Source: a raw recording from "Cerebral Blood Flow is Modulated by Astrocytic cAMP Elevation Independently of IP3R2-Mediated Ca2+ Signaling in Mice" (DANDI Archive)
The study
Astrocytes wrap the brain's blood vessels. The authors ask whether raising astrocyte cAMP changes vessel diameter, and whether this needs calcium release through the IP3 receptor type 2 (IP3R2). bPAC, a bacterial enzyme that makes cAMP under blue light, was expressed in mouse cortical astrocytes by AAV.

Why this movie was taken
It is one of many recordings comparing IP3R2 wild-type and knockout mice, not chosen for what it shows; it may be uneventful. This mouse is wild-type, female, 14 weeks, awake. Somatosensory cortex is seen from above with a one-photon macroscope. Astrocytes carry Pink Flamindo (560 nm excitation), brighter as cAMP rises; vessels are dark, single cells unresolved. Left: fluorescence, fixed contrast. Right: smoothed change from the first 18 s, -12.3% (black) to +12.3% (white), mid-grey none. Blue light 18.9 to 19.9 s; the even flash then is light leaking into the camera. Clip 0 to 119.2 s, 150 frames, 0.8 s apart, each averaging 4 raw frames; an excerpt of a longer recording. No motion or bleaching correction; blood volume, movement and bleaching also change brightness. Scale not recorded.

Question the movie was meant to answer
Does brightness over the tissue or the vessels change after the blue pulse, and if so when, where and in which direction?

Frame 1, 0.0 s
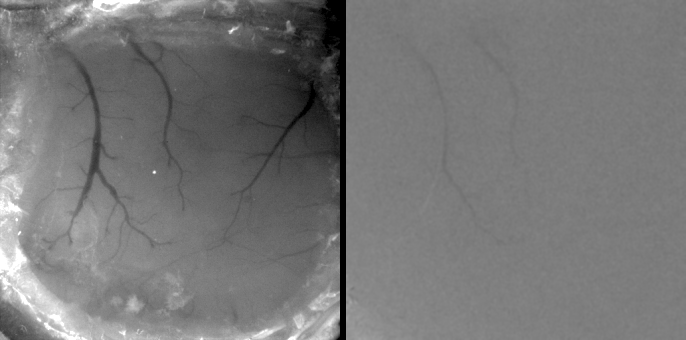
Beneath the window, somatosensory cortex carries its pial vessels over a sheet of astrocytes, whose endfeet wrap the vessels that dive into the tissue. Smooth muscle sets arteriolar width from moment to moment, and astrocytes may influence it through signals such as potassium, prostaglandins and adenosine. Here they express bPAC, so the coming blue pulse should make cAMP directly inside them, bypassing their receptors. Pink Flamindo should report the rise, and the vessels will show whether it is followed by a change in diameter. Since this mouse has IP3R2, astrocytic calcium release from internal stores remains available.

For now the cortex is at rest, before any blue light. The parenchyma glows diffusely with basal sensor fluorescence, while three branching vessel trees stand out dark, because blood lacks the sensor and haemoglobin absorbs strongly near 560 nm. The tissue sits close to its baseline mean, so cAMP shows no obvious departure. The left and middle trunks are slightly darker than their own average, and one daughter branch of the left tree slightly lighter. In an awake mouse that probably reflects spontaneous changes in vessel calibre or a small brain shift; one frame cannot separate them, nor arteries from veins.

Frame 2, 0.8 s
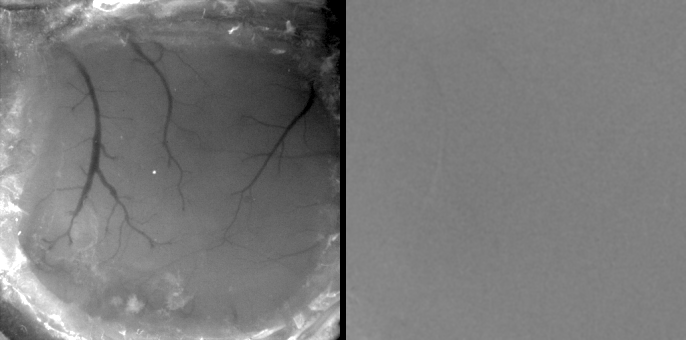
The cortex is still at rest, and the astrocytes show no cAMP change beyond the ordinary flicker: Pink Flamindo fluorescence over the parenchyma stays within a fraction of a percent or so of its baseline, with no patch or perivascular zone standing out.

The large vessels have moved back toward their own average. The darkening along the left and middle trunks has almost gone, leaving only a faint light trace along the lower left trunk near its fork, while the vessel outlines show no obvious change in width. A reversal within 0.8 s is quick for the slow spontaneous contraction and relaxation of arteriolar smooth muscle, which in awake mice typically cycles over about ten seconds. A slight brain shift or a brief change in blood content is therefore at least as likely as a change in vessel tone. This weakens calibre change as the reading of the first frame, and shows how much the vessel signal can fluctuate without bPAC activation.

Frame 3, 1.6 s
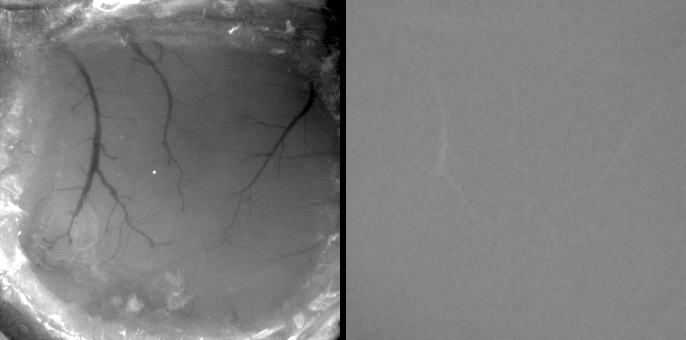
The left vessel tree now absorbs slightly less light, probably because it holds a little less blood as part of the spontaneous fluctuation of the awake cortex. Its trunk and fork, with the daughter branch running toward the middle tree, stand about a percent lighter than the surrounding tissue, and the middle trunk shows a fainter trace.

The left trunk has gone from dark through near neutral to light in 1.6 s. A purely sideways brain shift should pair a light edge with a dark one, but here the lightening is mostly one-sided. That makes slight narrowing or reduced blood content more plausible than my last note allowed, though a focus change remains possible and no narrowing is visible in the outline.

The parenchyma brightens evenly by roughly half a percent. With bPAC not yet activated and no local pattern, less blood in the tissue or unsteady illumination is likelier than astrocytic cAMP.

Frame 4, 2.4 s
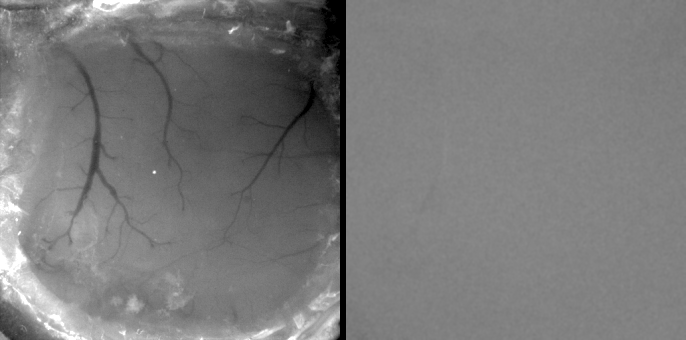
The left vessel tree has returned almost to its average absorption, so its brief lightening was a passing fluctuation rather than the start of sustained constriction. The trunk and the daughter branch running toward the middle tree have lost their light trace. Only a hairline of lightening remains along one side of the trunk, with a faint darkening along the other daughter branch below the fork, both barely above noise.

Vessel signal has now swung from dark to light and back within 2.4 s, faster than spontaneous vasomotion, which elsewhere cycles at around 0.1 Hz [PMC11023696]. The cortex has not measurably shifted sideways, so displacement of the brain is a poor explanation. A small, quick change in the blood the vessel holds, perhaps with breathing or a change of posture, or a slight focus change remains possible; none of these is measured here.

The parenchyma has slipped back slightly toward baseline, evenly, so astrocytic cAMP shows no local change before bPAC is activated.

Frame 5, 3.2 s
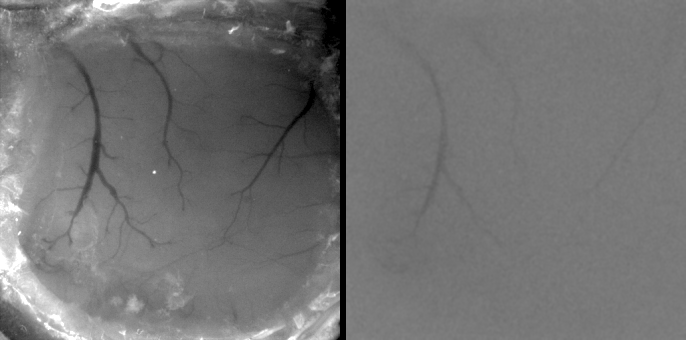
All three vessel trees now absorb slightly more light together, probably because they briefly hold more blood. The left trunk, both its daughter branches and a fine side branch are about a percent darker than the tissue around them, with fainter darkening along the middle and right trunks. The change has one sign, no matching light edges and no measurable sideways displacement, so brain shift does not explain it. A small dilation would fit, but no outline visibly widens, and a change within 0.8 s is fast for smooth muscle.

The parenchyma also dims, by a little under one percent, fairly evenly and out past the edge of the exposed cortex, while the left trunk itself falls by about two percent. A lamp flicker should not dim the blood-filled trunk more than twice as much as the tissue, so extra blood probably contributes, although unsteady illumination or a focus change could add the part that reaches beyond the cortex. None of this needs falling astrocytic cAMP. bPAC is still unstimulated, so this belongs to the resting fluctuation against which any later response must be judged.

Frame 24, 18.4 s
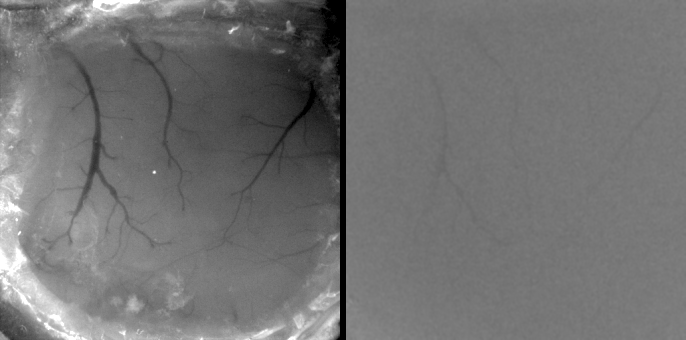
The cortex reaches the blue pulse still at rest: its astrocytes have shown no local cAMP rise, although its vessels have not been quiet. Around 8 s all three vessel trees lightened together, the left trunk by about 1.4% against the tissue, while the parenchyma brightened by almost two percent and the tissue above the cortical rim by about three. By 9.6 s the left trunk was a few percent narrower, and all of this had reversed within a few more seconds. A brief fall in blood content would brighten vessels and tissue together, because blood shadows the fluorescence. In other awake mice, locomotion rapidly lowers haemoglobin in large draining and meningeal veins [PMC11931294], but running was not recorded here and these vessels are not identified as veins.

By 18.4 s the vessels again absorb slightly more light together, as at 3.2 s, and Pink Flamindo fluorescence over the parenchyma sits about a percent below baseline, evenly. It was near baseline 0.8 s earlier, so this is fast flicker rather than falling cAMP or steady bleaching.

A response to bPAC should therefore outlast these few-second swings and exceed roughly two percent before it can be credited to astrocytes.

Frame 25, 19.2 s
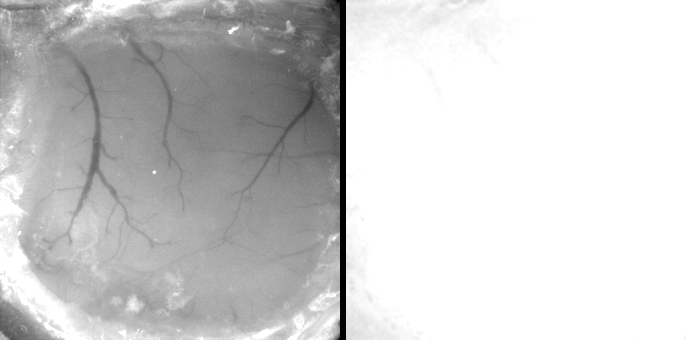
The blue pulse is now reaching the cortex, so astrocytic bPAC should be starting to convert ATP to cAMP, but this frame cannot show whether it has. Brightness rises beyond the display limit over nearly the whole field, including most of the blood-filled vessels, which carry no sensor. The jump appears at once and extends past the exposed cortex, as expected from blue light reaching the camera, and it would hide any Pink Flamindo response.

The left trunk's upper end rises slightly less than the tissue beside it. Haemoglobin also absorbs blue light strongly, so blood may be reducing the stray light there; this is not evidence of dilation.

All three vessel trees keep their branching and apparent width, though the flash lowers their contrast. In other systems, bPAC stays active for many seconds after light ends, so its cAMP could accumulate beyond this pulse. The signal that remains once the light is off will be the first fair test.

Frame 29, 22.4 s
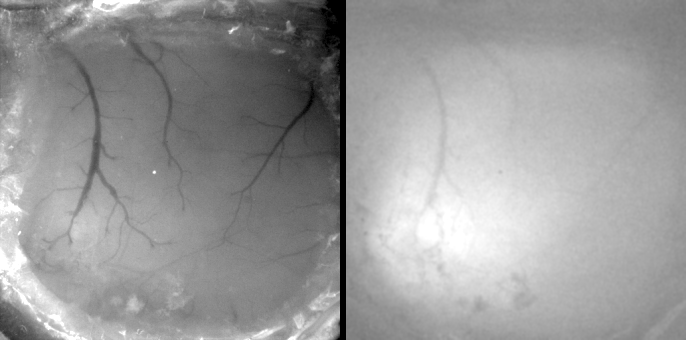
The astrocytes have probably raised their cAMP, most strongly around the terminal branches of the left vessel tree. With the blue light off, Pink Flamindo is about 12% brighter there, against roughly 6% in cortex toward the right tree and about 2% beyond the cortical edge. This far exceeds the resting flicker and has lasted over two seconds. The focus probably reflects where blue light or AAV expression was strongest; opaque patches near the lower edge rise by only about five percent, so lingering camera light alone is a poor explanation.

The first frame after the pulse still carries an even glow that reaches past the cortex and has mostly faded by the next frame, so the early fall in brightness is residual blue light, not falling cAMP. Measured against that glow, the focus climbs over the first second or so and then holds. That suits bPAC: in neurons, a current opened by its cAMP peaked about 1.2 s after a light flash began [PMC8522238]. Blue-light activation of the sensor itself is less likely, since cells with Pink Flamindo alone responded little to blue light [PMC5544736].

The left trunk stood out most strongly at 21.6 s because it brightened less than the sensor-bearing tissue, yet it stays above its own baseline, lit by the surrounding astrocytes. Its width is within about two percent of rest, so a vascular response is not established.

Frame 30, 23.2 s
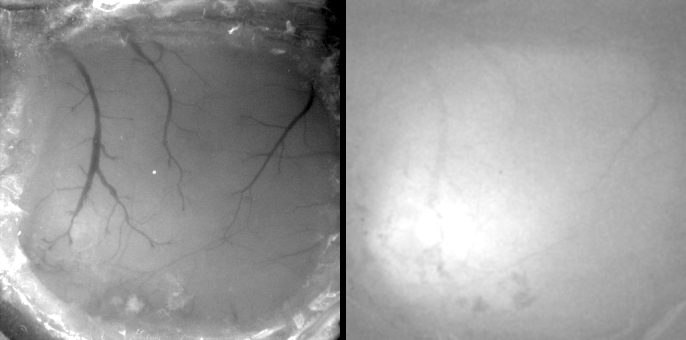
The astrocytes around the left tree's terminal branches probably still hold raised cAMP and may be adding to it. Pink Flamindo there has brightened by a little under one percent, to about 13% above baseline, and the area at the change map's limit has spread around the fork's lower branches, while the distant cortex changes little. A step this size is within the resting flicker, so continued bPAC synthesis needs later frames to confirm it.

The vessels in this step behave as they did at rest. The left trunk, darkened against the tissue since the pulse, has regained about half of that difference in 0.8 s, while the middle and right trunks remain about half a percent dark. Such a quick change fits shifting blood content or focus better than smooth-muscle tone, and no outline clearly changes width. The trunk now brightens almost as much in proportion as the tissue, because much of the light seen over a vessel comes from astrocytes around and beneath it; a small change in blood content is therefore hard to separate from the sensor's glow.

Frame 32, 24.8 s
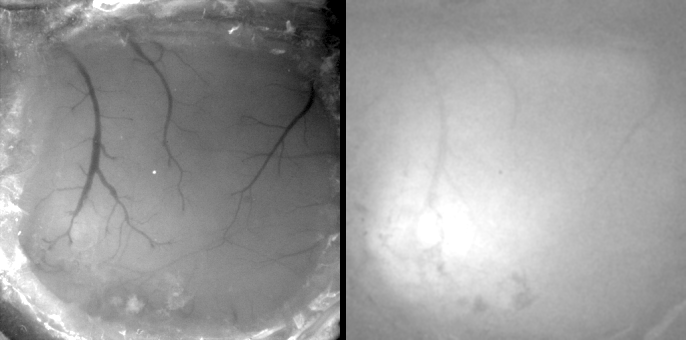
The astrocytes around the left tree's terminal branches still appear to hold raised cAMP about five seconds after the blue pulse, with no clear further accumulation. Pink Flamindo there stays 12 to 13% above baseline on both sides of a small vessel, with a weaker rise, near 6%, toward the right tree. The focus dipped by about a percent at 24.0 s and mostly recovered by 24.8 s, so the extra brightening I noted at 23.2 s now looks like flicker rather than continued bPAC synthesis. Production and breakdown of cAMP may be roughly balanced, or the sensor may be reporting a level that is no longer changing.

All three vessel trees stood out darker against the tissue at 24.0 s as the whole field dimmed, repeating the pairing seen before the pulse and again suggesting a brief rise in blood content. By 24.8 s the tissue had rebrightened and the right tree faded, but the left and middle trunks remain slightly darker than their surroundings. Slightly more blood there is possible. The left trunk measures about two percent wider than at rest, which is within its resting swings, so dilation is not established.

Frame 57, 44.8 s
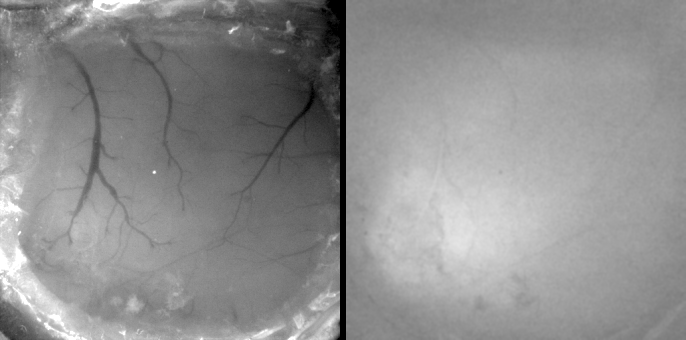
The astrocytes held their Pink Flamindo signal high for about 14 s after the pulse and then began to lose it. Around the left tree's terminal branches it stayed at 12 to 13% until about 34 s, without climbing further. By 44.8 s it has fallen to about 9% on the side toward the middle tree and 7% on the other, while cortex toward the right tree is near 5%.

A plateau followed by decline suits cAMP: bPAC lingers in the dark, with a response half-time of about 10 s in neurons [PMC8522238], and phosphodiesterases then clear its product. Photoactivation of the related sensor R-GECO1 decays within about a second [PMC3586699], so a similar artefact is unlikely to last this long. Bleaching alone would not produce a plateau or preferentially erase the focus.

Between about 24 and 39 s the left trunk averaged some two percent wider, above its resting average, while its daughter branch toward the middle tree and the right trunk did not widen. That hints at a small, local dilation but is too slight to establish one. Around 41 to 43 s the tissue beyond the cortical rim brightened and the upper left and middle trunks narrowed by a few percent, much as around 8 s, and the widening was briefly lost.

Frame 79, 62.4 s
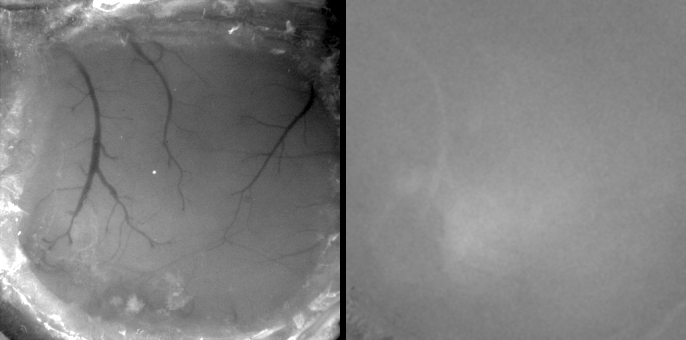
The astrocytes have lost most of their Pink Flamindo rise by about 43 seconds after the pulse, and they have lost it at different rates. Beside the left tree's terminal branches, on the side toward the middle tree, the focus has fallen from about nine percent to about four. Across the small vessel, where the signal began almost equally high, it is down to about one percent, with a fairly sharp border along the vessel. Cortex toward the right tree rose only half as much, yet still stands two to three percent above baseline, whereas cortex beside the upper left trunk is near one.

Falling cAMP, as bPAC relaxes and phosphodiesterases break it down, fits the general decline. A saturated sensor should have kept the brightest patch high for longest, but part of that patch fades first, at about 50 s to half its plateau, against about 55 s just across the vessel and 60 s toward the right tree. Neighbouring territories may clear cAMP at different rates, or a fixed difference such as overlying tissue or absorbing vessels may alter what is seen; bleaching was not measured.

The left trunk and fork are about one percent lighter than their surroundings, but they were darker three seconds earlier, and the earlier slight widening of the trunk is no longer apparent. This is resting-type flicker, so lasting constriction or dilation remains unsupported.

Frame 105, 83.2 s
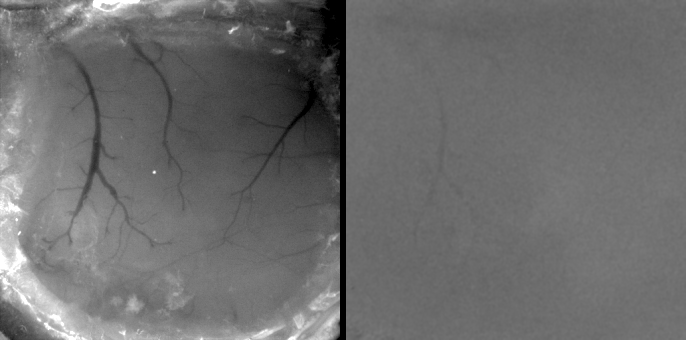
The astrocytes have lost the remaining Pink Flamindo focus by about 63 seconds after the pulse, so any cAMP rise has probably been cleared. The side of the small vessel away from the middle tree reached baseline at about 69 s and the other side at about 77 s; both now sit nearly two percent below it. The wider cortex also lies about one percent below baseline, which suits slow bleaching as well as more blood in the tissue.

The former core is now no brighter than its surroundings, while a faint relative brightness remains off toward the right tree. This continues the order seen at 62.4 s: cortex around the left tree fades first and cortex toward the right tree last, although the latter rose less. A single decay rate should leave the core highest, so the decline differs between territories. Faster cAMP clearance near the left tree, or a fixed difference in the overlying or blood-containing tissue, could explain it.

The three trunks lightened together at about 81 s, the left by about 1.5%, and then returned, the left ending slightly dark at 83.2 s, with no lasting outline change. Such a brief swing resembles a passing fall in blood content and argues against lasting constriction of the large vessels.

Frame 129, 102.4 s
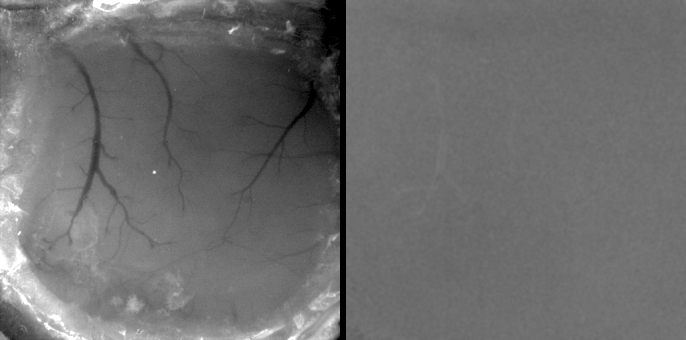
The cortex has settled into an even state about 83 seconds after the pulse, and its astrocytes show no remaining cAMP signal that Pink Flamindo can reveal. The parenchyma sits roughly one to two percent below baseline, much as at 83.2 s, so the decline has nearly levelled off. Slow bleaching or slightly more blood in the tissue could explain this small, even deficit, without requiring cAMP to fall below its resting level.

The faint relative brightness toward the right tree has faded, and the former core now nearly matches its surroundings. Lasting local bleaching should have left a deficit there, so I favour uneven cAMP clearance, with the slowest territory now caught up, for the pattern at 83.2 s.

The left trunk and fork are slightly light, but all three trees went from clearly light to faintly dark within about three seconds, while the field dimmed with them. That matches the flicker before the pulse, in which vessels and tissue brighten or darken together as if blood content were changing. The outlines keep their width to within a few percent, so no lasting change in vessel calibre is supported.

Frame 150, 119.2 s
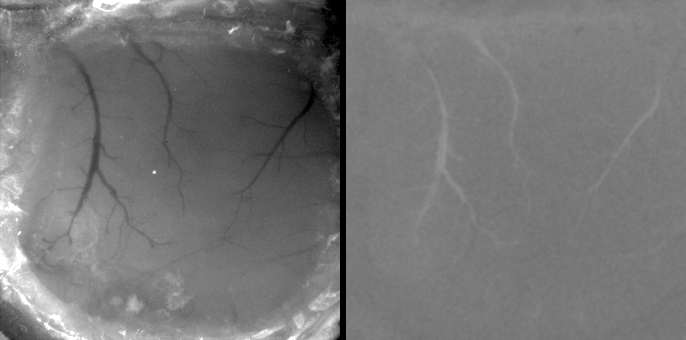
The large vessels now absorb less light, about one to two percent less than the tissue around them, probably because they hold less blood, with some movement or focus change as well. All three trees have stayed light for at least three seconds, fading but not reversing at 117.6 s. The left trunk peaked near 116.8 s at about 2.6%, the largest such swing in the movie, while the right trunk became clearest by 119.2 s. The left trunk is also some three percent narrower than at rest, so slight constriction is possible. Tissue above the cortical rim brightened by more than three percent and lost fine detail, which favours some movement. The pattern resembles the swing at 8 s, before any blue light, and in other awake mice locomotion rapidly lowers haemoglobin in large draining and meningeal veins [PMC11931294]; neither running nor vessel type is known here. Coming about 97 seconds after the pulse, it cannot be tied to bPAC.

The astrocytes show no new local cAMP rise: Pink Flamindo over the parenchyma is fairly even, within about a percent of baseline. It briefly rose slightly above baseline at 116.8 s as the vessels lightened, so part of the small late deficit is reversible and cannot all be bleaching. Overall, the tissue brightened after the pulse and decayed by about 83 s; a vascular response remains unproven.

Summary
Astrocytes expressing bPAC convert ATP to cAMP when blue light activates the enzyme, and phosphodiesterases break it down again. Pink Flamindo should brighten as cAMP rises, while blood-filled vessels stay dark. Until 18.4 s the resting cortex fluctuated by about one percent, reaching two percent around 8 s, when all three vessel trees lightened together. Vessels usually brightened or darkened in step with the tissue but more strongly, as expected from changing blood content. The flash at 19.2 s hid any response. By 22.4 s the astrocytes were brighter across the cortex, by about 12% around the left tree's terminal branches and 6% toward the right tree. The focus stayed at 12 to 13% until about 34 s, then declined. This plateau favours cAMP over sensor photoactivation, which in the related sensor R-GECO1 decays within about a second [PMC3586699]. By 62.4 s the focus had fallen to about four percent, and by about 77 s it was gone. The pial vessels showed no large or lasting width change, although the left trunk averaged about two percent wider between roughly 24 and 39 s.

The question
The movie answers this partly. Tissue brightness clearly increased after the pulse: the rise is present by 22.4 s, strongest around the left tree's terminal branches, high until about 34 s and back at baseline by about 77 s at the focus and by 83 s everywhere. Raised astrocytic cAMP is the likely cause, but no control without bPAC is shown; elsewhere, cells with Pink Flamindo alone responded little to blue light [PMC5544736]. The flash hides the true onset. The vessels brightened less than the tissue for about 15 s, which the sensor's glow largely explains. The left trunk's slight widening recurs in another recording from this mouse, but the right trunk and one daughter branch did not share it clearly, so dilation is suggested, not shown. At the end the vessels lightened by one to two percent against tissue, with the left trunk about three percent narrower, too late to tie to the pulse. One wild-type recording cannot test IP3R2.

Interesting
1. The astrocyte signal faded unevenly. It fell to half its plateau at about 50 s on one side of a small vessel, 55 s on the other and 60 s toward the right tree. Another recording from this mouse faded in a similar order, so the cause is probably a fixed local difference: uneven cAMP clearance, or overlying tissue and blood. I am confident of the asymmetry, not its cause. A blood-volume reference channel and phosphodiesterase inhibition would help.

2. The response held for about 14 s after a one-second pulse. This could reflect lingering bPAC activity balanced by breakdown; bPAC responses in neurons decay with a half-time of about 10 s [PMC8522238]. My confidence is moderate. Graded pulses and a sensor-only animal would separate synthesis from photoactivation.

3. All three vessel trees lightened together around 8 s and again near 117 s, with brighter tissue above the cortical rim. Locomotion can rapidly empty large draining and meningeal veins [PMC11931294], but a focus change probably adds to the second event. I am confident of the lightening, but not that it is purely vascular. Motion tracking, pupil tracking and two-photon diameter measurements could decide.

